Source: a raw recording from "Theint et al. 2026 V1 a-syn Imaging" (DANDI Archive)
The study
Lewy body dementias involve alpha-synuclein aggregates in cortical neurons and impaired visual perception. The authors injected primary visual cortex (V1) of Thy1-jRGECO1a mice with alpha-synuclein pre-formed fibrils, which seed aggregates, or a control solution, and imaged the awake mice through a cranial window over the following months.

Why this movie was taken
It is one of many recordings made to compare spontaneous and visually evoked activity between groups and over time. Mouse 285, awake and head-fixed, faces a black screen 3 months after injection; the file does not say which injection it got. Two-photon imaging of upper-layer V1. jRGECO1a (shown in grey) brightens when neurons and their processes fire; it does not report aggregates. Left: fluorescence. Right: dF/F of the same field against each pixel's 30th percentile, black 0% to white +96%; faint flickering grain is photon noise. Pixels 1.1 µm. Raw rate 10 Hz, 4 frames averaged, so 0.4 s per frame; 150 frames, 0 to 59.6 s, excerpted from a 3000-frame recording. Frames are rigidly aligned and smoothed; motion in depth remains. Fast events are blurred, and steady signal is absent on the right. No stimulus events. The view may be rotated or mirrored.

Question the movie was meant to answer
Which parts of the field show spontaneous calcium activity, when, how often, and how coordinated is it?

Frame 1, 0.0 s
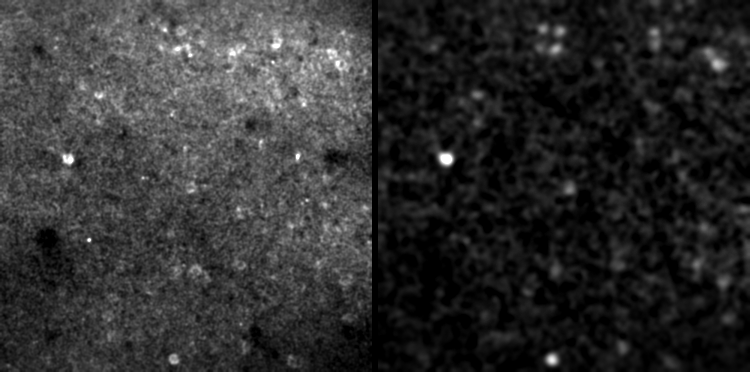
In this awake mouse's upper-layer V1, a small minority of neurons is active while most of the field is near baseline. The Thy1 promoter drives jRGECO1a mainly in excitatory pyramidal neurons [PMC6181368]. Several somata appear as rings because the indicator fills the cytoplasm and is largely kept out of the nucleus; the haze between them is neuropil, the mixed dendrites and axons, and the dark gaps are probably blood vessels. When a neuron spikes, voltage-gated channels admit calcium, which binds the indicator. In Thy1-jRGECO1a lines the signal then halves in roughly 110-180 ms [PMC6181368], so each bright cell reports spikes from about the last half second, probably a burst if the rise is large.

One soma is at the top of the dF/F scale, a second near the field's edge is also strongly raised, and a loose cluster and a few scattered cells are modestly raised. The neuropil is only about 5% above its baseline, so any population-wide event now is weak. Some compact bright spots in fluorescence have no dF/F counterpart, so their signal is steady; they may be indicator accumulated in lysosomes, known for jRGECO1a [PMC4846379], and cannot be read as synuclein aggregates.

With a black screen, activity should reflect internal drive and behavioural state. The recording will test whether these cells fire repeatedly, and together or independently; it cannot by itself reveal a fibril effect.

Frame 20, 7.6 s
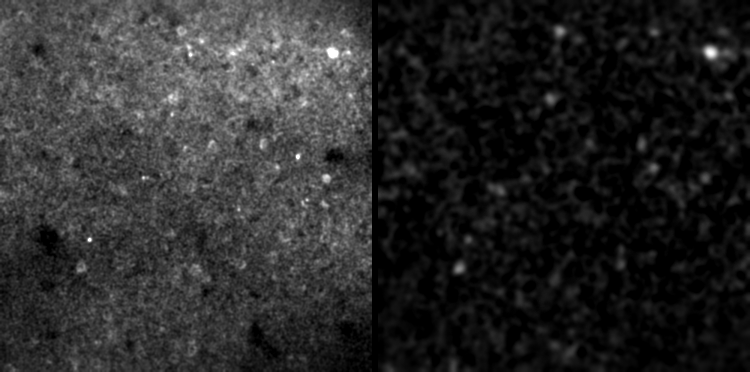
The neurons take turns: brief activity passes between different small sets of cells over a neuropil that waxes and wanes weakly. The most active soma sags at 0.4-0.8 s, returns to the top of the dF/F scale at 1.2 s and reaches baseline only after 2.4 s, so it probably fired at least two bursts; the active cell near the field's edge had already gone quiet by 1.2 s. The neuropil is about 8% above baseline at 2.0 s, but at or below it at 4.8 and 6.4 s, so background drive is not constant.

The clearest repeat is a neuron in the brighter part of the field: modest at 2.4 s, strong from 3.2 to 4.4 s, quiet at 5.2 s and strong again from 6.8 s until now, two bursts of about a second or more each. Its close neighbour, brighter than it at 0.0 s, does not join in equally. The first of these bursts ends as other strong cells fire near the two opposite edges at 4.4-4.8 s.

At 6.4 s, four nearby cells rise together in and beside the earlier loose cluster, with only partly overlapping membership. Shared local input could explain this, but one grouping cannot exclude chance. Focus drift is less likely, since steady spots persist and neighbouring cells change independently.

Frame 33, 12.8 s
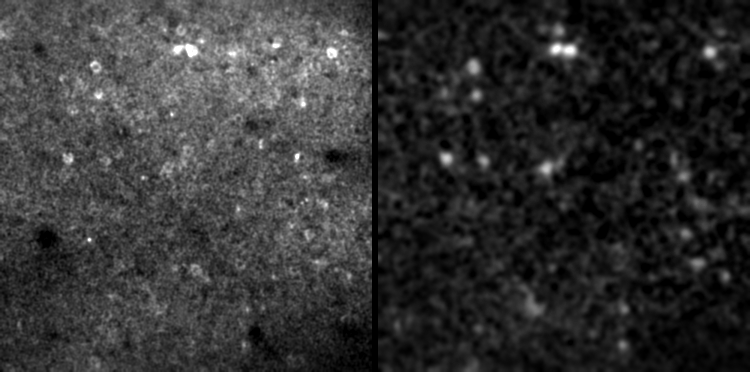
The neurons shift from taking turns to firing together: about ten or more cells spread across the field are raised now, after near-quiet at 12.0 s. The neuropil had already brightened broadly at 8.4-9.2 s, to about 9% above baseline, with only modestly raised somata, so diffuse dendritic and axonal activity can rise without strong local firing. Activity then thinned, with one strong cell inside the field at 10.4 s and two adjacent neurons at 11.2 s that were near baseline by 12.0 s.

The recruitment builds within two frames: one cell of a touching pair starts at 12.4 s, and both are at the top of the dF/F scale now. Only the other member of this pair had fired at 6.4-6.8 s. Several scattered neurons on the other side of the field and weaker ones elsewhere join. The repeating neuron takes part, its third strong rise after those ending at 4.4 and 7.6 s, so its bursts come at uneven intervals. The neuropil climbs from about 1% to 9% above baseline between 12.0 s and now, yet most other cells stay dark, so this is a partial ensemble riding on a shared rise.

Shared recurrent input or a change in arousal or movement could recruit such separated cells, but behaviour is not shown. Depth motion may alter some cells, yet most steady spots persist. At 0.4 s per frame, firing order cannot be resolved.

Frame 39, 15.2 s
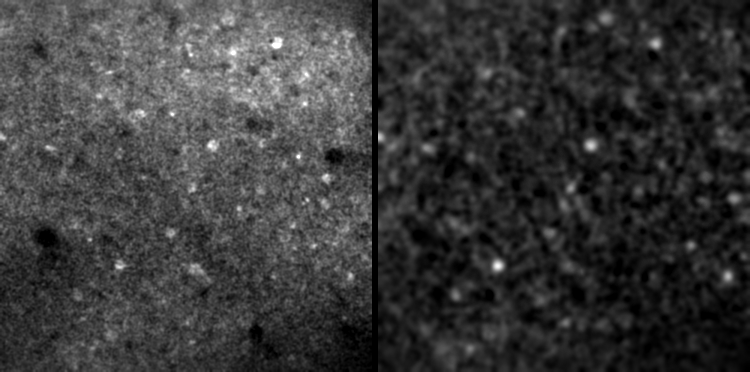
The ensemble's membership turns over within about a second, but the population stays more active than before: about ten cells are raised in most frames since 12.8 s, roughly twice the earlier number. At 13.2 s the touching pair is much dimmer and most other members recruited at 12.8 s have faded, while a neuron in the brighter part of the field strengthens and a new one fires. At 13.6 s only one of the pair is strongly raised again, so its two cells have at least partly separate inputs. Two close neighbours in mid-field then rise together at 14.4 s and fade by now, when a different scattered set is active. Individual cells thus stop quickly, perhaps through recurrent inhibition or spike adaptation, while something keeps recruiting others.

The neuropil now stands about 13% above its baseline, the largest rise so far, and the increase covers the whole field. In mouse V1, neuropil modulation is highly coherent over hundreds of micrometres [PMC5519560], so this fits widespread synaptic drive, possibly with a change in arousal.

One cell is strong at 13.6 s, weaker at 14.0 s and strong again at 14.4 s. A steady spot beside it also dims at 14.0 s, and dims again now. Quiet cells and compact spots have changed sharpness since about 11 s, so the imaged plane is probably drifting in depth, which may mimic a second burst there.

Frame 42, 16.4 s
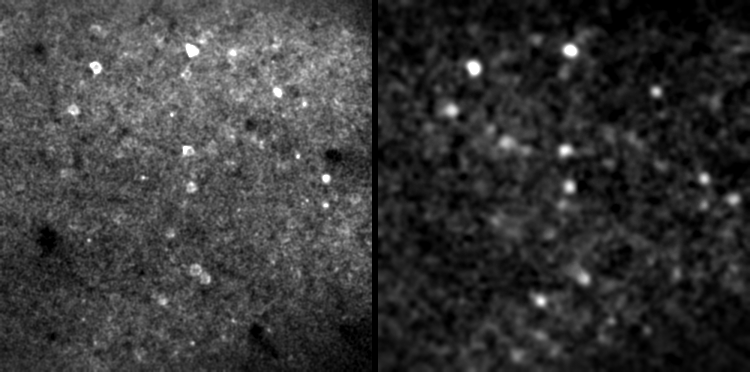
A second peak of co-activity comes about 3.6 s after the one at 12.8 s, without a quiet interval between them. Many cells already fire at 15.6 s, the strongest being two close mid-field neighbours, a third neuron lower in the field and one near the edge. By 16.0 s one neighbour stays at the top of the dF/F scale while its partner and the lower-field cell have dimmed, so their firing overlaps without matching.

Roughly fifteen separated neurons are then raised together. The two strongest had reached only about half the scale one frame earlier, which fits a burst that began at 16.0 s and intensified. One of them is a member of the touching pair from 12.8 s; its partner stays low this time. The neuropil is about 12% above baseline, close to its peak at 15.2 s, so shared drive reaches far more tissue than the subset of somata it brings to strong firing. Recurrent input or a change in arousal could supply it.

A few compact spots come and go and the plane has drifted, so depth motion may alter individual cells. The two strongest cells rise over two frames in different parts of the field while most steady spots persist, so a change of depth alone is unlikely to explain them.

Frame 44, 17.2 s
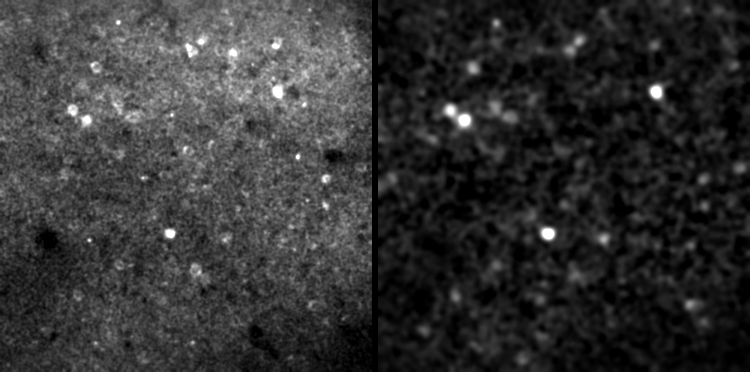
The active set turns over without shrinking: some neurons drop out while others start or keep firing, and about fifteen remain raised at 16.8 s and now. Close mid-field members fade first, falling by a third or more by 16.8 s. The two strongest cells hold through 16.8 s and are only modestly raised now, a drop within a frame or so that fits spiking stopping and calcium being cleared.

Meanwhile, a neuron only weakly raised at 16.4 s jumps to the top of the dF/F scale at 16.8 s and stays there, and an earlier member climbs to match it, so both probably kept spiking. A third neuron appears abruptly now beside an already active neighbour, so adjacent cells are active together but with different onsets.

The neuropil remains about 9% above baseline, as it has for most of the time since 12.8 s. Shared drive has therefore probably lasted several seconds, with each cell's own inputs and excitability setting when it fires within that period. Depth motion could alter single cells, but opposite changes among neighbours, with several steady spots persisting, make it an unlikely sole cause.

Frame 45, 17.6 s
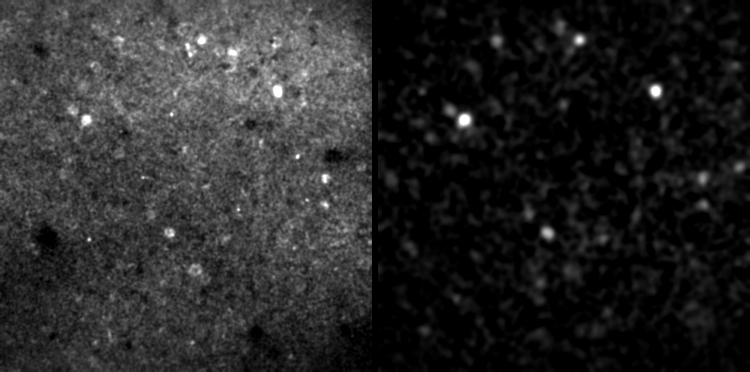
The excitable period that began near 12.8 s now collapses: within one frame the neuropil falls from about 9% to 1% above baseline and the number of active cells drops by nearly half. Three widely separated neurons stay strong. In the adjacent active pair, one cell stays at the top of the dF/F scale while its partner drops to a weak rise, so the neighbours differ in when they stop as well as when they start. The strongly active mid-field neuron falls to a moderate level, and its nucleus now shows as a dark centre. Most likely its spiking slowed or stopped and calcium is being cleared. Near the brighter edge, one neuron strengthens as its close neighbour fades, so turnover continues.

The joint fall of neuropil and somata fits withdrawal of shared drive, perhaps as recurrent activity ends or arousal drops. Some faint outlines change, but the sharpness of quiet structures shows no large change from 17.2 s, so a depth shift is unlikely to explain a fall across the whole field. The cells that stay strong probably kept spiking on their own inputs.

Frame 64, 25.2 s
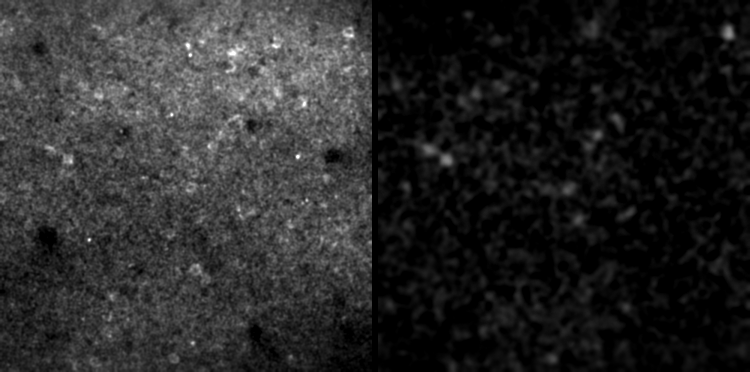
The population goes nearly silent twice, with a recruitment between. The last strong cells of the second ensemble are near baseline by 18.8 s, when two others, in the upper part of the field, are still firing. At 19.6-20.0 s no soma stands out and the neuropil sinks to about 11% below its baseline. Recruitment then returns abruptly: at 20.4 s three widely separated neurons, one in the lower field and one at its edge, are strongly raised. A close neighbour of one of them joins by 20.8 s, and the neuropil follows to about 5% above baseline at 21.2 s. One of these cells, which is also the most active soma of the first seconds, fires again at 21.6 s as its neighbours fade. Only weak cells remain at 22.8 s, and the second lull follows at 24.0 s.

That recurrent neuron is again the first to fire strongly, at 24.8 s with the neuropil, and is only modestly active now, with a neighbouring soma or process, while a distant neuron near the edge has joined.

Somata and neuropil rising and falling together suggests shared drive waxing and waning, probably through recurrent input or arousal. Compact spots and other quiet structures keep their contrast through both lulls, so neither lost focus nor dimmer illumination readily explains them. The neuron that leads both recoveries may be unusually excitable or strongly driven.

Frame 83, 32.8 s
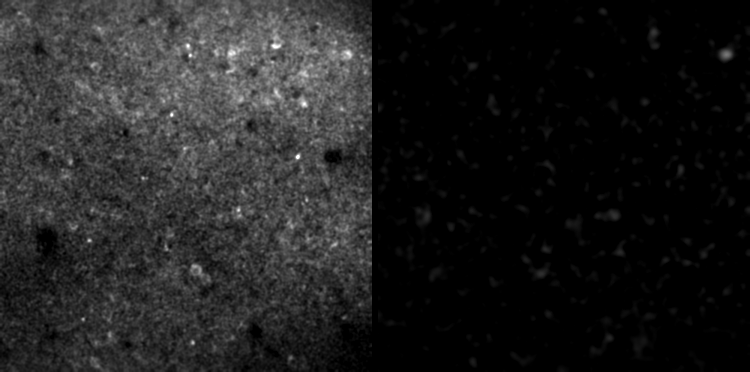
The population cycles through another recruitment and falls back into near-silence. Two cells near the field's edge fire in turn, one moderately at 26.4 s and another, close by, strongly at 27.6 s, while most others stay quiet. At 28.0-28.4 s two widely separated neurons reach the top of the dF/F scale, and at 28.8 s about seven separated cells are raised as the neuropil brightens broadly to about 7% above baseline. The neuropil sinks at 29.2-29.6 s and rises again to a second peak at 30.8 s, when a largely different set is active. Shared drive thus comes in two pulses about 2 s apart, and each brings different neurons to threshold. One of the later cells stays at the top of the scale through 31.2 s and is still raised at 31.6 s as the neuropil falls, so it probably kept spiking on its own inputs.

Now only one edge cell is clearly raised. It was also active at 28.8 s, whereas its close neighbour was active at 25.2 and 27.6 s, so proximity does not make them fire together.

This lull began at 32.0-32.4 s and is shallower than those at 20.0 and 24.0 s, with the neuropil about 7% below baseline. Withdrawn recurrent input or lower arousal could explain it. A depth shift is unlikely, since steady spots and other quiet structures keep their contrast.

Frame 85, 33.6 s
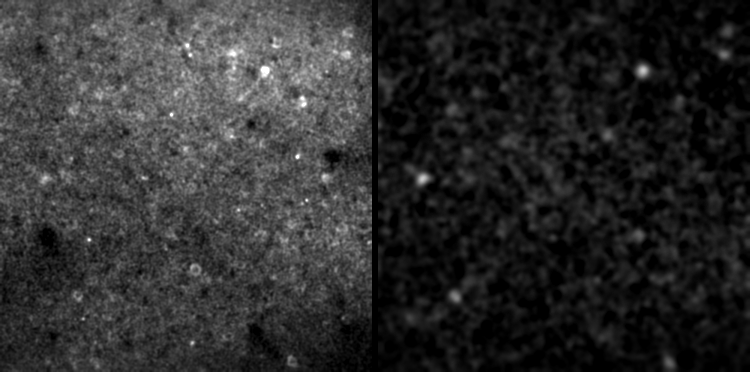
The lull ends abruptly: after about a second of near-silence, a few neurons are recruited again and the neuropil brightens across most of the field within a frame, from below baseline to about 5% above it. At 33.2 s the last active edge cell has faded and no soma stands out. Now two widely separated neurons are strongly raised and a third moderately, with several weaker ones. The abrupt onset suggests that spikes arrived within the same 0.4 s, faster than a wave of activity could be tracked here.

Somata and neuropil rising together support the idea of a shared excitable state, perhaps from renewed recurrent input or a jump in arousal; the neuropil rise is broad although few somata fire strongly. The edge cell is weakly raised again alongside a nearby soma, so these neighbours can overlap even though they often fire apart.

A few spots and cell outlines change, so a small depth shift could alter some cells, but several steady spots and the quiet ring-shaped soma persist, making it an unlikely explanation for the strong cells or the diffuse rise.

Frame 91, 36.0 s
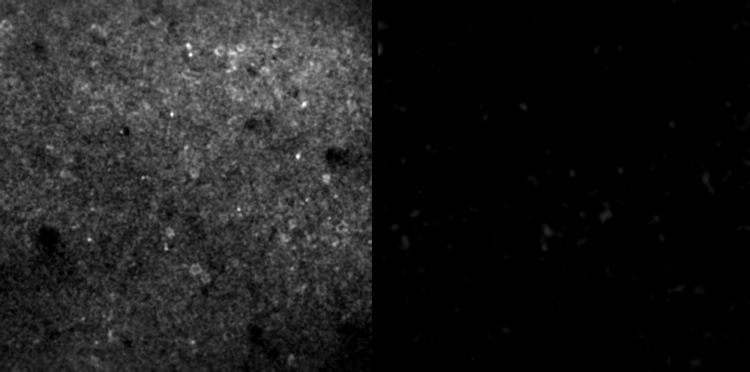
The recruitment that began at 33.6 s runs as a relay for about 1.5 s and then collapses into another near-silence. By 34.0 s two of the first three cells have faded and the other has weakened, while two other separated neurons take over, one beside a fading cell. Few cells stand out at 34.4 s, but at 34.8 s nearly ten are moderately raised, including the neuron in the brighter part of the field that was strong at 33.6 s. It persists at 35.2 s and is gone at 35.6 s, when a corner cell is the strongest. Now no soma clearly stands out and the neuropil is about 11% below its baseline, as deep as at 20.0 s.

Such turnover fits a brief excitable period in which each cell's own inputs decide when it fires. The neuropil drops at 35.2 s, partly rebounds, and drops again now, each within a frame and evenly across the field. Steady spots keep nearly all their contrast through these drops, so they more likely reflect withdrawn dendritic and axonal activity than lost focus or illumination. Quiet ring-shaped somata stand out now, probably because the bright haze around them has fallen.

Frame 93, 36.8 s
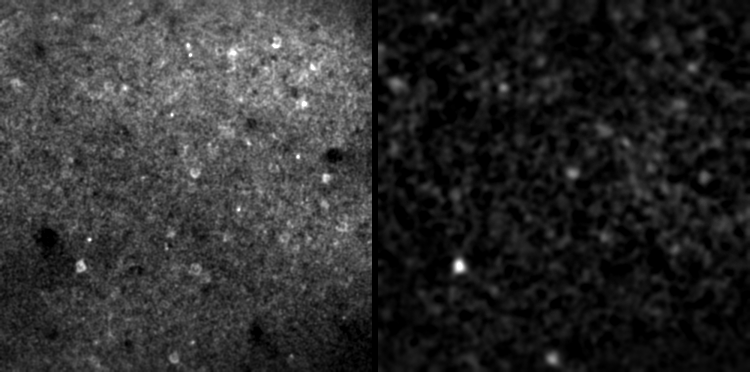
The near-silence at 36.0 s ends within one frame, but only a few neurons fire strongly, so this is a sparse recruitment rather than another broad ensemble. At 36.4 s a neuron near one of the probable vessels jumps to the top of the dF/F scale, joined by a distant cell in the brighter part of the field and a weaker mid-field cell. The first stays strong now, so it probably kept spiking, while the other two fall to near baseline. A neuron near the edge and another in mid-field take over more modestly, continuing the turnover seen in earlier episodes.

The diffuse signal rises at 36.4 s and again now, which could reflect growing dendritic and axonal activity. Some faint outlines change, however, so depth motion may contribute. The strongest cell is better evidence of spiking: it was barely visible at 36.0 s, although a steady spot close beside it was already in focus and has barely changed since.

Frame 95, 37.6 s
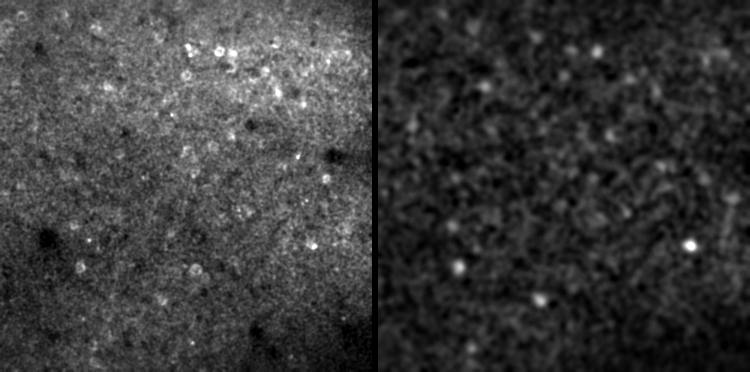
A broader recruitment follows the sparse one. At 37.2 s the neuron near the probable vessel is still at the top of the dF/F scale while the mid-field and edge cells have faded, so this neuron probably kept spiking on its own inputs after its companions stopped; the neuropil stays modestly raised. Now it is only moderately raised and its dark nucleus is clearer, which fits calcium being cleared after roughly a second of firing.

Within the same frame, a distant neuron jumps to the top of the scale, and another in the lower mid-field and one in the brighter region become active, with several weaker cells. The neuropil leaps to about 14% above baseline, matching or exceeding its height at 15.2 s, and does so across the whole field. Renewed recurrent input or arousal could recruit this new set and fill the neuropil with synaptic activity.

Quiet ring-shaped somata sharpen and fine processes appear, as some did around 15-17 s, so depth motion probably adds to the weaker cells; a movement of the mouse could both shift the brain and raise arousal, but behaviour is not shown. Several steady spots stay in focus, including one beside the vessel-side neuron, so a focus change alone is unlikely to explain the strongest newcomer.

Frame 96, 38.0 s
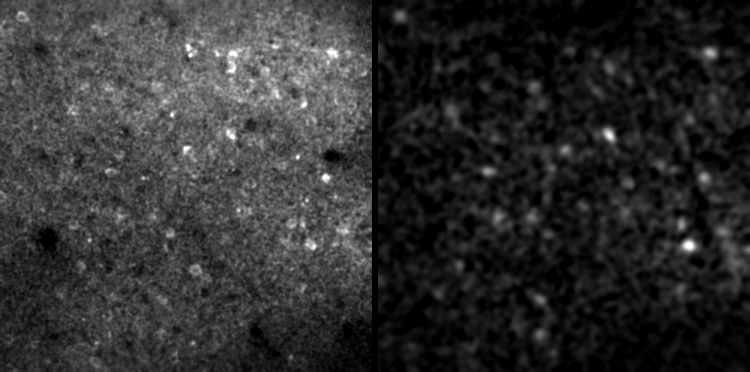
The broader recruitment turns over within one frame instead of ending in silence. The neuron that had jumped to the top of the dF/F scale at 37.6 s stays there, so it probably kept spiking, while the active lower mid-field cell weakens and the one in the brighter region drops to baseline. The vessel-side neuron is also near baseline, completing an episode of roughly 1.5 s.

A mid-field neuron that was only weakly raised now fires strongly, and a widely separated cell in the brighter region brightens abruptly. Several scattered cells rise more modestly, so different inputs probably carry different neurons over threshold while excitation lasts.

The diffuse signal falls even as these cells start, so it does not track the number of active somata here. Depth motion probably contributes, since some ring-shaped outlines fade or change and may exaggerate the losses. A quiet ring-shaped soma and several steady spots persist, however, making a focus change alone unlikely to explain the strongest newcomers.

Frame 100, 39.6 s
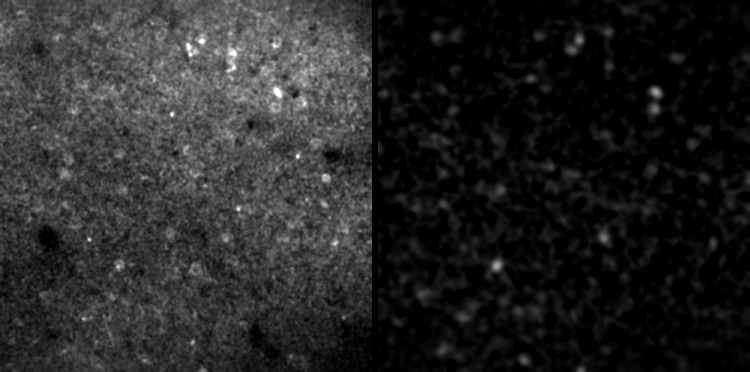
The excitable period continues as a second relay of neurons, peaks and then fades. The neuron strong since 37.6 s holds until 38.4 s, when a distant cell fires abruptly, but both are only weakly raised by 38.8 s. About six other separated neurons are moderately active at that point. Three of them strengthen by 39.2 s, and two more cells, in the upper part of the field, join them, so nearly as many cells are active as in the ensembles at 12.8-17.2 s, although the neuropil is only about 4% above baseline. One in the brighter region builds over three frames from 38.4 s, which fits spikes adding calcium faster than it is cleared; it was also strong at 16.8-17.6 s. Others peak within one or two.

Now most have faded and the diffuse signal is low. The slow-building cell is still moderately raised, and a neuron in the lower field has started. One strong mid-field cell fell almost to baseline within 0.4 s, which the indicator allows, since it halves in under 0.2 s in such mice [PMC6181368]; its spiking probably stopped soon after 39.2 s. A ring-shaped neighbour of the slow-building cell has newly brightened. A soma at the same place was active at 21.2 s, so it probably fires rather than only coming into focus.

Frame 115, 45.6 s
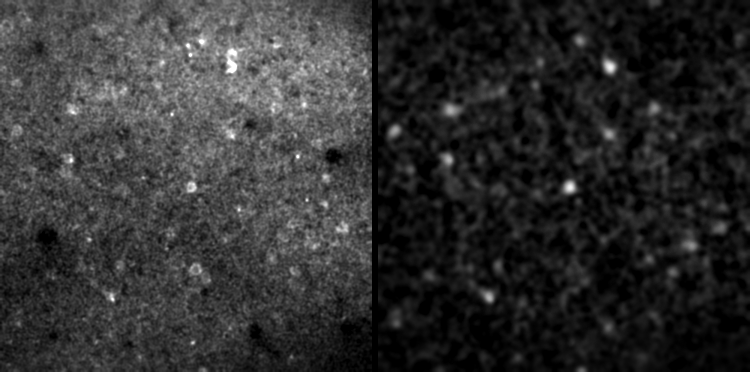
The population passes through several seconds of sparse, shifting activity, broken by near-silences, and then recruits a broader ensemble. The slow-building neuron stays raised at 40.8 and 41.6 s, while other members change around it, then is near baseline in a brief lull at 42.0 s. A distant cell, the same one that led the recoveries at 20.4 and 24.8 s, fires from 42.4 s and reaches the top of the dF/F scale at 42.8 s. A neuron in the brighter region is strong at 43.6 s. The field is nearly silent at 44.4 s, and at 44.8 s one cell at the edge dominates.

Now about ten separated neurons are raised. Three are repeats: the cell strong at 42.4-42.8 s, quiet in between; one that was raised at 40.8 s; and the lower cell of a bright touching pair, which has risen and fallen since 43.6 s. Ensembles thus reuse some members in new combinations, probably because shared drive meets each cell's own inputs. This pair is not the one that fired at 12.8 s, and its upper member stays steady, so it may be stored indicator rather than a silent neuron.

The neuropil also rises, to about 7% above baseline after a lull of about 9% below it. Focus may alter weaker cells, but persistent steady spots make it an unlikely sole cause of the strongest ones.

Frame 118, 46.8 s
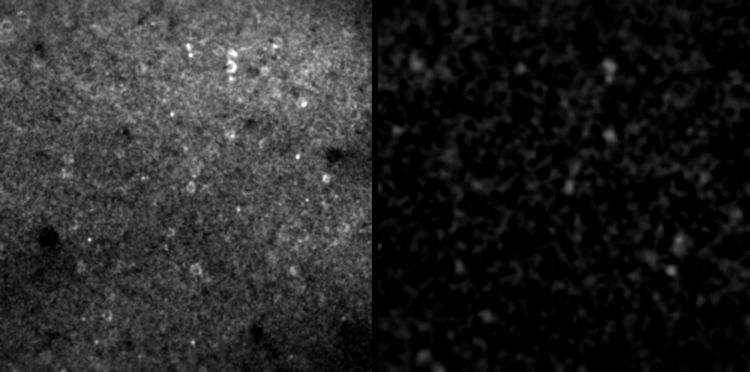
The ensemble fades to sparse, weak activity within about 1.2 s, with its members stopping at different times. By 46.0 s the raised cell of the bright touching pair and the lower-field neuron are near baseline, while the strongest mid-field neuron is still almost at its peak. Another lower-field neuron fires for one frame, and weak activity appears by 46.4 s in a small group on the opposite side of the lower half, part of which is still weakly raised now.

The mid-field neuron gives the clearest decay: about half its peak at 46.4 s and only faintly raised now. Its ring-shaped soma stays recognisable throughout, so the fall probably reflects spiking stopping and calcium being cleared rather than lost focus. The indicator halves in under 0.2 s in such mice [PMC6181368], so a few late spikes may have prolonged it.

The neuropil falls stepwise too, which fits waning shared drive. As the haze thins, some quiet ring-shaped outlines become easier to see. Several steady spots persist, and the faint return of the touching pair's lower cell may be renewed firing.

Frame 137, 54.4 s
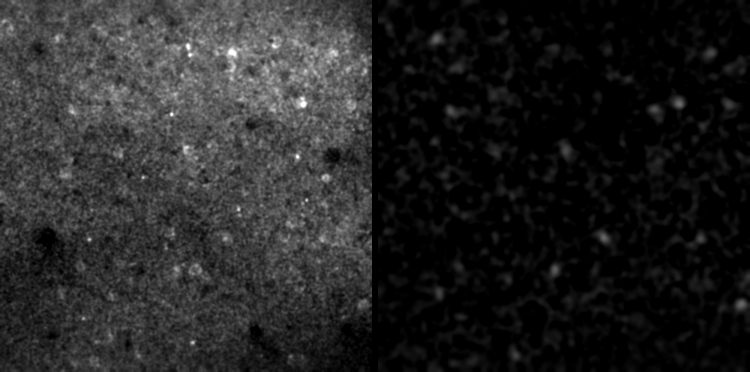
The population builds, falls into a lull as deep as those at 20.0 and 36.0 s, then recruits strongly again. At 48.0 s the neuropil rises diffusely with a few moderately active cells, and at 48.8 s an edge cell reaches the top of the dF/F scale with three other separated neurons. By 49.2 s activity concentrates in a group in the brighter region, where the neuropil rise is also strongest, which suggests local excitation or uneven depth motion. At 50.4 s almost all somatic and neuropil signal is gone, with the neuropil about 11% below baseline. Some steady spots dim too, so focus may exaggerate this lull, but several spots and a quiet ring-shaped soma persist, which fits withdrawn shared drive.

Recovery begins with one cell: the vessel-side neuron that dominated 36.4-37.2 s fires at 50.8 s and is at the top of the scale at 51.2 s. At 51.6 s about ten separated cells are raised. By 52.0 s three separated neurons fire strongly, the brightest being the slow-building cell of 39.6 s, and one lies beside a curved, probably dendritic process. At 53.2 s these three are near baseline and other cells take over, including a close neighbour of the strongest one. That neighbour was also active at 49.2 s but not at 52.0 s, so the two alternate here, probably on partly separate inputs. Two other neurons peak at 54.0 s. Now only scattered weak cells remain and the neuropil has sunk, so this recruitment too is fading.

